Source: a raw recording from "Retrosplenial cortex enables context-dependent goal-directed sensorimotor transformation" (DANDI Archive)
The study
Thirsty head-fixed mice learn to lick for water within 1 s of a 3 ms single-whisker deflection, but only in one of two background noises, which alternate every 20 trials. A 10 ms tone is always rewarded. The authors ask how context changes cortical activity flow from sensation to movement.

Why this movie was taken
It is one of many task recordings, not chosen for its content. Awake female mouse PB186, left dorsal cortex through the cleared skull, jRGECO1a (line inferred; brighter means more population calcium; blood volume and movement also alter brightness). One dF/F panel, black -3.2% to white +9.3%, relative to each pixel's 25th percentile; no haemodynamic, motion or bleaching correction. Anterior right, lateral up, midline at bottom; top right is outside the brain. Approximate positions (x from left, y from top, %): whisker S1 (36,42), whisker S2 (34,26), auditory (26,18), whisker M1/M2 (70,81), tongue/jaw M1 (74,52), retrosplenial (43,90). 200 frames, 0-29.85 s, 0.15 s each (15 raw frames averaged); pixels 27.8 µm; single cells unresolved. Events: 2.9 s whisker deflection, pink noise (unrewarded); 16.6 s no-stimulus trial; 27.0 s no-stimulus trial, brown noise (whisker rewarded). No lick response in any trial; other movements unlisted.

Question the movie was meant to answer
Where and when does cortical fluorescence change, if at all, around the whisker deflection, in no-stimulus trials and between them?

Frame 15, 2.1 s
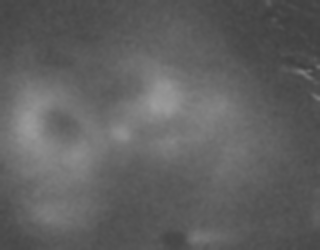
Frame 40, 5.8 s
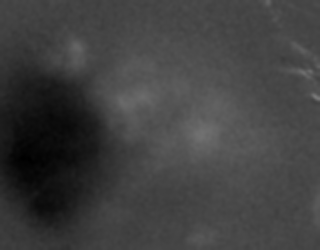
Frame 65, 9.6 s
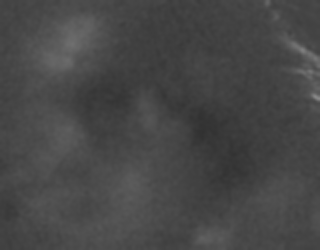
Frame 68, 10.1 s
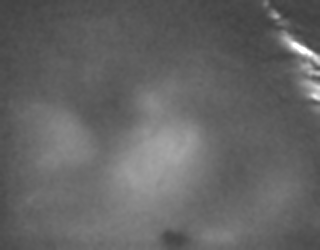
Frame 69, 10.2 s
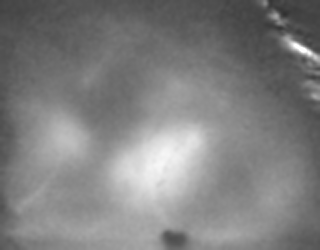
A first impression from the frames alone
One small higher-visual patch switches independently and in both directions. Frames: nearly the same oval patch is selectively low at 1.7 s, a dim hole in an active ring at 2.1 s, the strongest isolated focus at 15.3 s, and again a dark hole at 28.9 s. The 1.7 s and 15.3 s ovals have a similar tilt. My notes treated these as separate events. Inference: neurons in one area, perhaps a rostrolateral visuotactile area, may have their own drive and enter active or inactive states out of step with surrounding visual cortex. The same footprint with opposite sign is harder to explain by a passing wave.

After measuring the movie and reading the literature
Small visual patch sometimes departs from its neighbours
A roughly one-millimetre spot near the front of a mouse's visual cortex shares about 95% of its brightness changes with its surroundings but now and then runs briefly brighter or dimmer than them; why it does so is not known.

What could not be tested comes first: retinotopy, eye or face movement, haemodynamic correction and the 100 Hz frames were unavailable, and rigid motion was not measured successfully. The area's identity and the cause are therefore open.

The reader saw one small patch behind whisker cortex switch bright and dark, out of step with visual cortex. One of four events is strong: at 15.3 s an oval of 1.25 x 0.7 mm stands 2.6% above its surround. The dark spots at 1.65 and 2.1 s overlap it (IoU 0.56, 0.43). The one at 28.95 s is weak (z -1.4, IoU 0.35).

'Switches independently' goes too far. The patch shares about 95% of its variance with its surround, without lag, at gain 1.26. The 2.1 s hole is a weaker rise, not an inactive area: its core had gone from -2.1 to +1.6% in one frame.

The place is nonetheless somewhat special. Without the 15.3 s event its residual SD exceeds that of 97% of sites, though somatosensory sites come close. Compact peaks of both signs gather here in 5 of 5 jRGECO1a movies from three mice, 32 bright and 27 dark episodes. Gain plus the display baseline could explain part of this: only 9 of 27 dark episodes have the patch above its baseline. Gain-corrected residuals keep both signs, but 0 of 4 other movies match 15.3 s. In the one tdTomato movie the residual is about ten times smaller. A vessel component explains about 9% of the residual here.

I first favoured passing fronts, since both late holes drift backwards. Counting all episodes went against it as a general account: of 46 trackable, 21 moved, 16 stayed, directions mixed. Neighbours with lags do not remove the 15.3 s event. The patch crossed threshold before V1 in 16 of 28 onsets and after it in 4, by one ad hoc threshold. A whisker response above its surround was not found (6 of 10 trials, p = 0.29), while the same test found wS1 and wS2.

My reading (0.6): a strongly coupled functional subdivision, perhaps rostrolateral by position, with larger gain and a small local signal of unknown cause. Own drive (0.15) and fronts alone (0.15) remain.

The source paper, searched by keyword, does not discuss this area. The nearest paper, PMC13537763, reports area-shaped shared fluctuations around parietal cortex. Only the single-episode, both-sign behaviour of one site was not found in print, and it is an ordinary kind of event.

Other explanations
A. Passing or spreading fronts alone (about 0.15). For: drift at 2.1-2.55 s and 28.95-29.25 s; visual cortex fills after 15.3 s. Against: 16 of 46 episodes stationary, mixed directions; neighbours at lags up to 0.3 s leave +2 to +3% at 15.3 s; no lag in the cross-correlation. True wave analysis needs the 100 Hz raw frames.
B. The patch has its own drive and switches between active and inactive states (about 0.15), the reader's view. For: 15.3 s, z 5-6; stationary episodes, 16 of 46; patch crosses threshold before V1 in 16 of 28 onsets, together in 8, later in 4 (single ad hoc threshold, V1 is one disc). Against: 95% shared variance; dark residuals z -1.4 to -3.5; the hole at 2.1 s is a weaker rise; one strong event in five movies.
C. Whisker or other movement drive (about 0.05). The local whisker test was negative: mean +0.06 to +0.12%, 6 of 10 trials positive, p = 0.29 and 0.14; the same test found wS1 and wS2 (9-10 of 10, p < 0.001), their sites chosen from the same average map. Raw patch did brighten (p = 0.005), with much of cortex. Spontaneous movement not testable without video.
D. Blood, vessel, motion or display (about 0.05). For: no correction; vessel component r = 0.30; edge component |r| up to 0.32 in other movies. Against: tdTomato, fast changes, footprint across the vessel.

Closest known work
Nearest: PMC13537763 (opened by passages): shared trial-to-trial neuropil fluctuations follow mesoscale areas around parietal cortex, independent of task, and are compared by its authors to widefield signals. Same: area-shaped shared fluctuation near RL. Differs: two-photon averages; no single bright and dark episodes. Left as new: only that one such site shows both signs in single trials here.
PMC12436497 (opened): RL has RLa and RLp subregions; RL structure in averaged spontaneous correlations of P10-11 mice. Same likely area; no single adult episodes.
PMC10015011 (opened): local source, sink and saddle waves in awake mouse voltage imaging, slow phase speeds near 3 mm/s. Same for the two drifting holes (about 1.6 mm/s); not tied to one area.
PMC6510533 (opened): ongoing fluctuations in visual areas including RL are mostly bilateral. We have one hemisphere.
PMC7179949 (opened): LocaNMF gives localised, session-stable components, with a jRGECO1a data set; method only.
PMC12894671 (opened): 5-Hz bouts in V1 and RSC; 0.15 s frames cannot test this.
PMC12365232 (opened): RL and A in learning; background.

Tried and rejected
Phase-correlation motion check failed (shifts of 35-96 px). Passing fronts as the main account: dropped after a check. Local whisker response: negative, with a working positive control; an earlier control, wS1 minus global, had failed to find the known response (p = 0.78). Lag of patch against ring: none. Cross-mouse vessel registration: r 0.35-0.48, not used, so in the other 2 indicator mice the mask is at atlas-like position only. Blob tracker uses a 14 px step and can hop between features. Could processing have made it? Subtracting each pixel's 25th percentile makes a high-gain area look bright above and dark below baseline; gain-fitting removes this and f11, f12 and f15 remain low while the ring is above baseline. Averaging 15 raw frames can merge phases of a fast rhythm into holes or rings, not excluded. The DoG filter favours compact blobs. The 30 s excerpts limit counts.

